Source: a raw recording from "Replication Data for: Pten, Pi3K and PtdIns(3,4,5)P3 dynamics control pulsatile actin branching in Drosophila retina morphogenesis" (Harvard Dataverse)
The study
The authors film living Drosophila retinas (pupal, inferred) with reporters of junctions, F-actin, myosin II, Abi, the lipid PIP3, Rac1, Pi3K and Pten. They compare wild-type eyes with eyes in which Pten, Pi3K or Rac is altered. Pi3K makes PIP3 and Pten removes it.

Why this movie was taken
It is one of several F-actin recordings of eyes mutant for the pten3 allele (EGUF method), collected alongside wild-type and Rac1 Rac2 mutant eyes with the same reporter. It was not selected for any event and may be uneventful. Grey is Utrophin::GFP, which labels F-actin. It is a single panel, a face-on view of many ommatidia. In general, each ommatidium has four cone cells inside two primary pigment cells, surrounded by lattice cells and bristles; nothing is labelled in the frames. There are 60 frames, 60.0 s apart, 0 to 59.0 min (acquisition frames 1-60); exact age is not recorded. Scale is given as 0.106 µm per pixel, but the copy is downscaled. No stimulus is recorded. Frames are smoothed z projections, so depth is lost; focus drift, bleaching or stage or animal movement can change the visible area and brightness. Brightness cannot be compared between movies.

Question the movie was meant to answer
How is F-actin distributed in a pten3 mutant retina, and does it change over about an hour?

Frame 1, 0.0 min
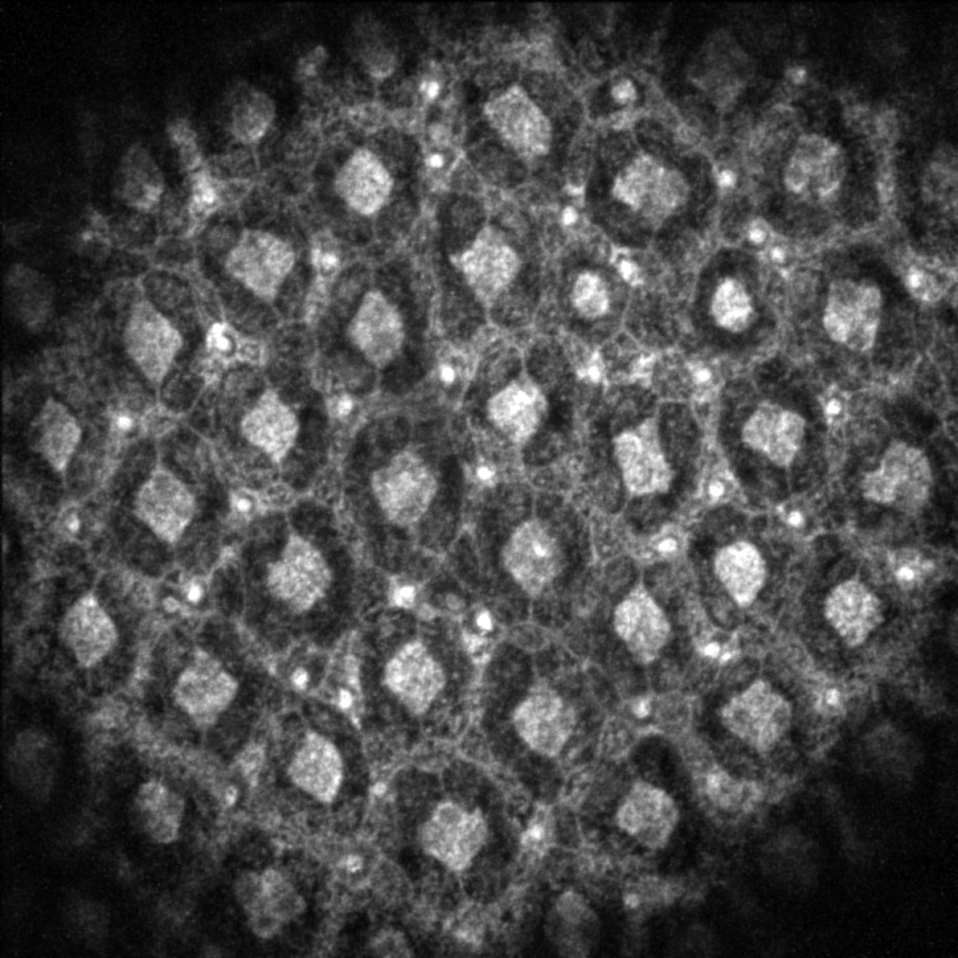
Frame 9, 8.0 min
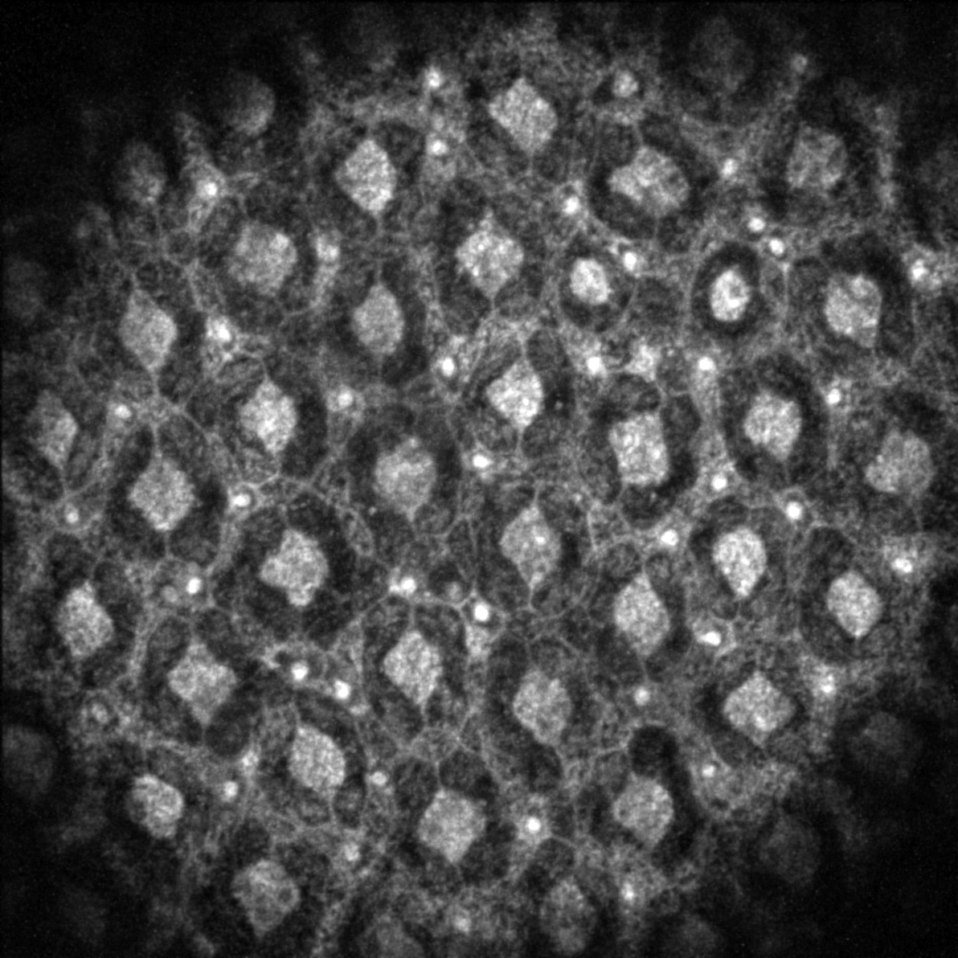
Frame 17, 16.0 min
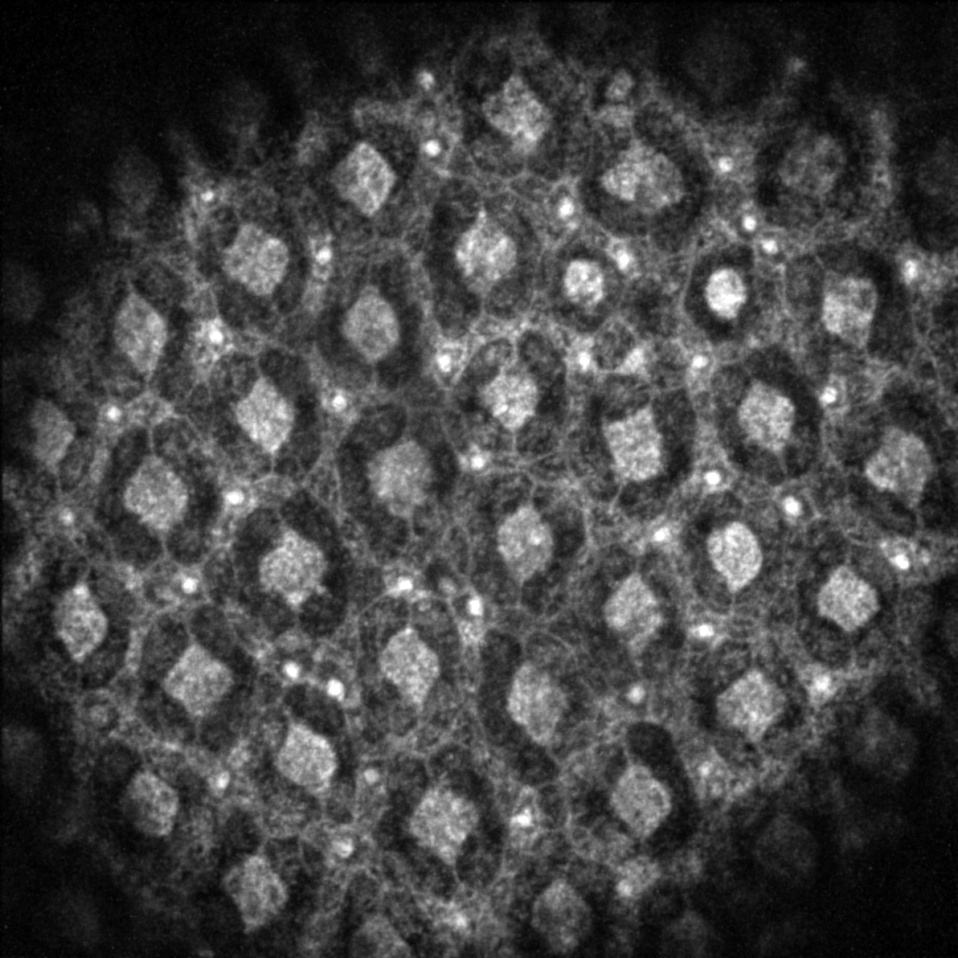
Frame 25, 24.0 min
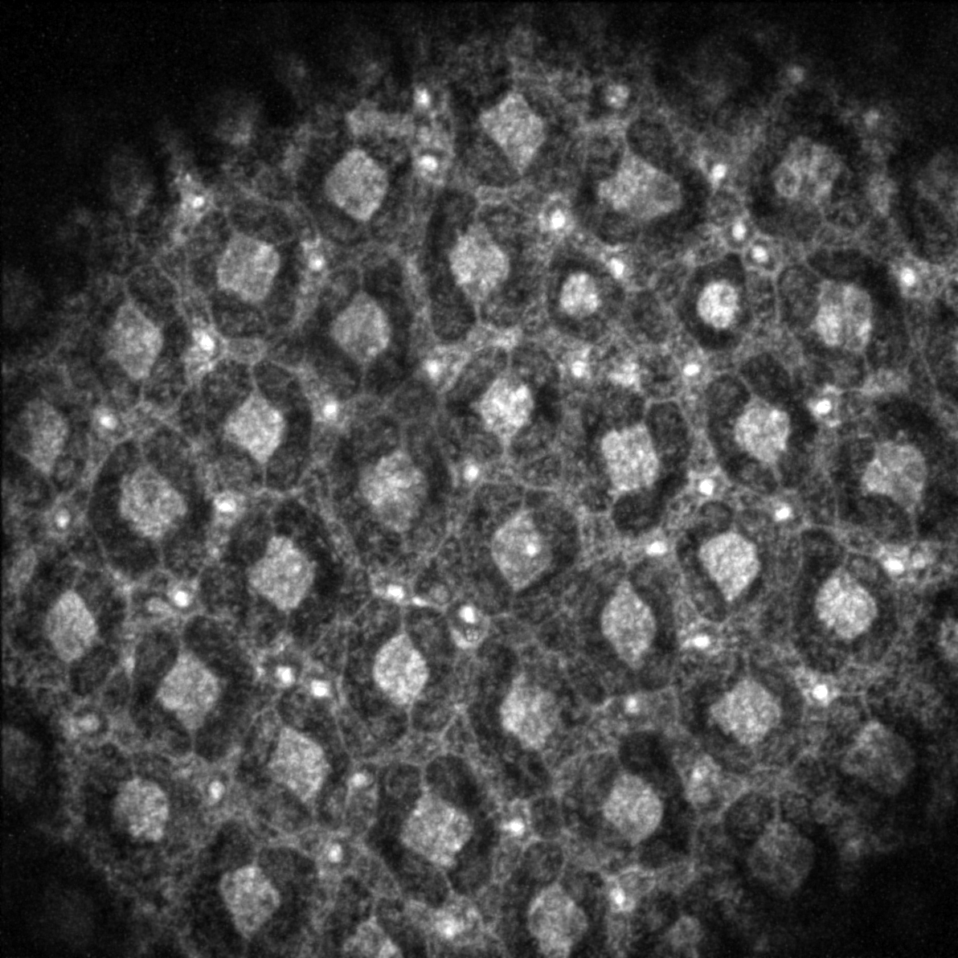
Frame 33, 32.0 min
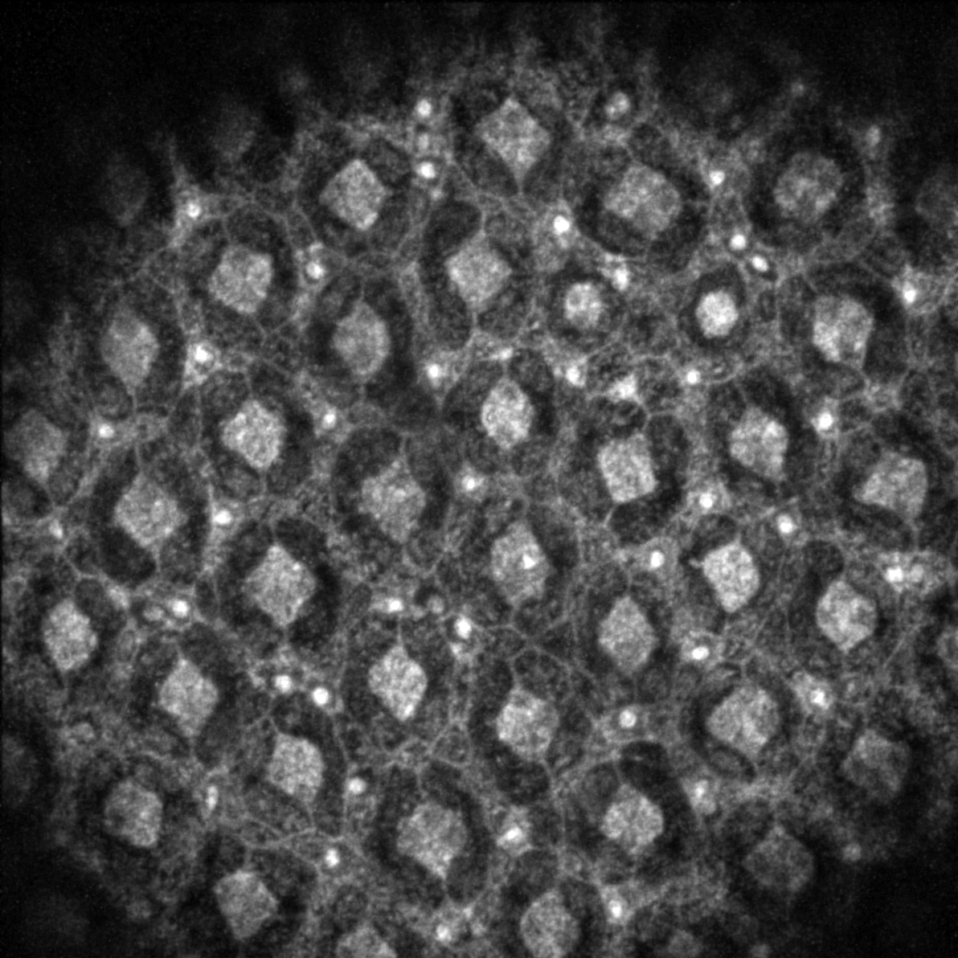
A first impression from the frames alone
Two adjacent ommatidia keep very small cone patches, and patterning oddities cluster around them. Seen: both cone F-actin patches stay at about half the usual area for the whole hour, inside narrow primary pigment rings, while the other ommatidia in focus are near normal size. The right-hand one starts among the brightest in the field. The same neighbourhood holds a persistent lattice actin patch, several closely spaced bright spots and rounded actin-poor cells. Earlier comparison found no patch this small in a second pten3 eye or in two wild-type eyes, so this is not a regular pten3 trait. Inference: missing cone cells, constricted apices that concentrate actin, or one local patterning fault affecting all these cells. Known: EGUF/GMR-hid eyes remove non-mutant cells by hid-driven death, so local cell loss or surviving unrecombined cells is an alternative to Pten loss itself.

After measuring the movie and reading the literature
Two neighbouring fly eye units are half-size
In one fly eye lacking the gene Pten, two adjacent eye units keep a central actin patch less than half the normal size inside a smaller ring of cells for a whole hour; a few missing cells would explain it, but cells were not counted and nothing ties it to Pten.

What would settle this, a count of cells per eye unit and a control eye made by the same EGUF method, is not available. What follows is one event: an adjacent pair, 2 of 30 tracked units in one of three pten3 eyes.

Each unit of the fly eye normally has four cone cells wrapped by two kidney-shaped primary pigment cells that meet at two poles (established). In this eye two neighbouring units are plainly smaller. Through all 60 frames their cone actin patches have median areas of 1190 and 1307 px, against 2715 ± 283 px (SD) for 28 others, whose smallest is 2002. The pair stay smallest at every threshold, though at the strictest the gap nearly closes. They are bright for most of the hour, so poor focus is unlikely. They do not grow toward normal size, so the difference arose before filming.

The dark ring around each patch is smaller too, about 49 px in outer radius against 66, while the lattice space of the left-hand unit is normal. This favours a reduced unit, with too few cone or primary pigment cells, over simple constriction of four cone cells. That is inference: borders inside the patch are not resolved, and total actin was not compared.

Normal units show thin actin lines where the two primary pigment cells meet. The pair have the lowest second-line score of 30, but the left one's strongest line exceeds that of two normal units, and a curved line crosses its ring at the last frame. A single wrapping cell is therefore only suggested, mainly for the right-hand unit. Projection and frame averaging could hide thin lines; they could not halve two patches while sparing 28 processed the same way.

The claim that bristle-like spots cluster here failed with a strict threshold; a looser, noisier one gave a slight excess near the left unit. The odd actin-poor cells nearby were seen, not counted.

No matching pair was seen in five other movies, but these comparisons are imperfect. Two dim edge tracks in the third pten3 eye and one wild-type patch (0.58 of median) measured small and were not rechecked, and few patches were tracked in one wild-type eye. A Rac1 Rac2 eye made by the EGUF method has one possible very small unit, or a bristle. Cell loss from the hid method, chance and Pten loss cannot be told apart.

Missing cone and primary pigment cells are known scoring classes (PMC2737617). New here is only a live hour of one such-looking pair. The source paper could not be read. This is a real but minor, sporadic fault.

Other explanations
1) Four cone cells with constricted apices that concentrate actin, about 18%. For: among the brightest patches; total actin per patch was not compared. Against: the outer ring is also small, and there is no relaxation in 60 min.
2) Delayed or poorly grown ommatidia with normal cell number, or hid survivors of another genotype, about 12%. For: EGUF eyes start mosaic. Genotype and cell size are unmeasured.
3) Section at another depth, about 5%. The z projection loses depth, so a wider apex outside the slab cannot be ruled out. Against: bright, sharp, with in-focus neighbours, and unchanged across the 78 px vertical jump at frame 41.
4) Segmentation, smoothing or averaging artefact, under 3% for size: same processing for all 30 units, all thresholds, visible in single frames. Higher for the missing lines, since projection and 5-7 frame averages can blur thin moving lines, although normal units keep theirs under the same averaging.
5) Extra small ommatidia squeezed in, about 2%: the spacing of the left unit is normal.

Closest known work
Nearest: PMC2737617 (passages opened), which scores missing cone cells and missing primary pigment cells as standard mis-patterning classes in mutant pupal eyes. Same: the kind of defect inferred here. Differs: fixed tissue, junction label, other genotypes. Left as new: only a live hour-long record of one adjacent pair in a pten3 EGUF eye.
PMC3886913 (passages opened): Notch and adhesion proteins make primary pigment cells enwrap cone cells; a single hbs-expressing cell spreads around them. Differs: engineered Notch background.
PMC3914906 (passages opened): loss of Pros or dPax2 reduces cone cell number; lz>dpp gives under four cone cells in 6.3% of ommatidia. Differs: genotype and label.
PMC11578588 (passages opened): caspase activity contributes to delayed cone cell differentiation in emc mutants; a lead only for the hid alternative.
PMC3411472 (passages opened): uses EGUF eyes; the passages read concern larval discs.
PMC4807833 (opening of abstract only): PTEN overexpression eye phenotype and its modifier.

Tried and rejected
The first segmentation run returned no output and one tracking run failed on a library argument; both were rerun. The cut separating cone patches from bristle spots and dim edge objects (about 1180 px here, 1800 in other2) was set by eye. A sigma-6 size comparison across movies mixed bristle spots with cone patches and was not used. The solidity filter lost many wild-type patches. Bristle clustering was tested and not supported. Focus, threshold and drift were examined and are unlikely causes. Not done: total actin per patch, rechecking the 1330 px wild-type patch and the two dim edge tracks in other3.

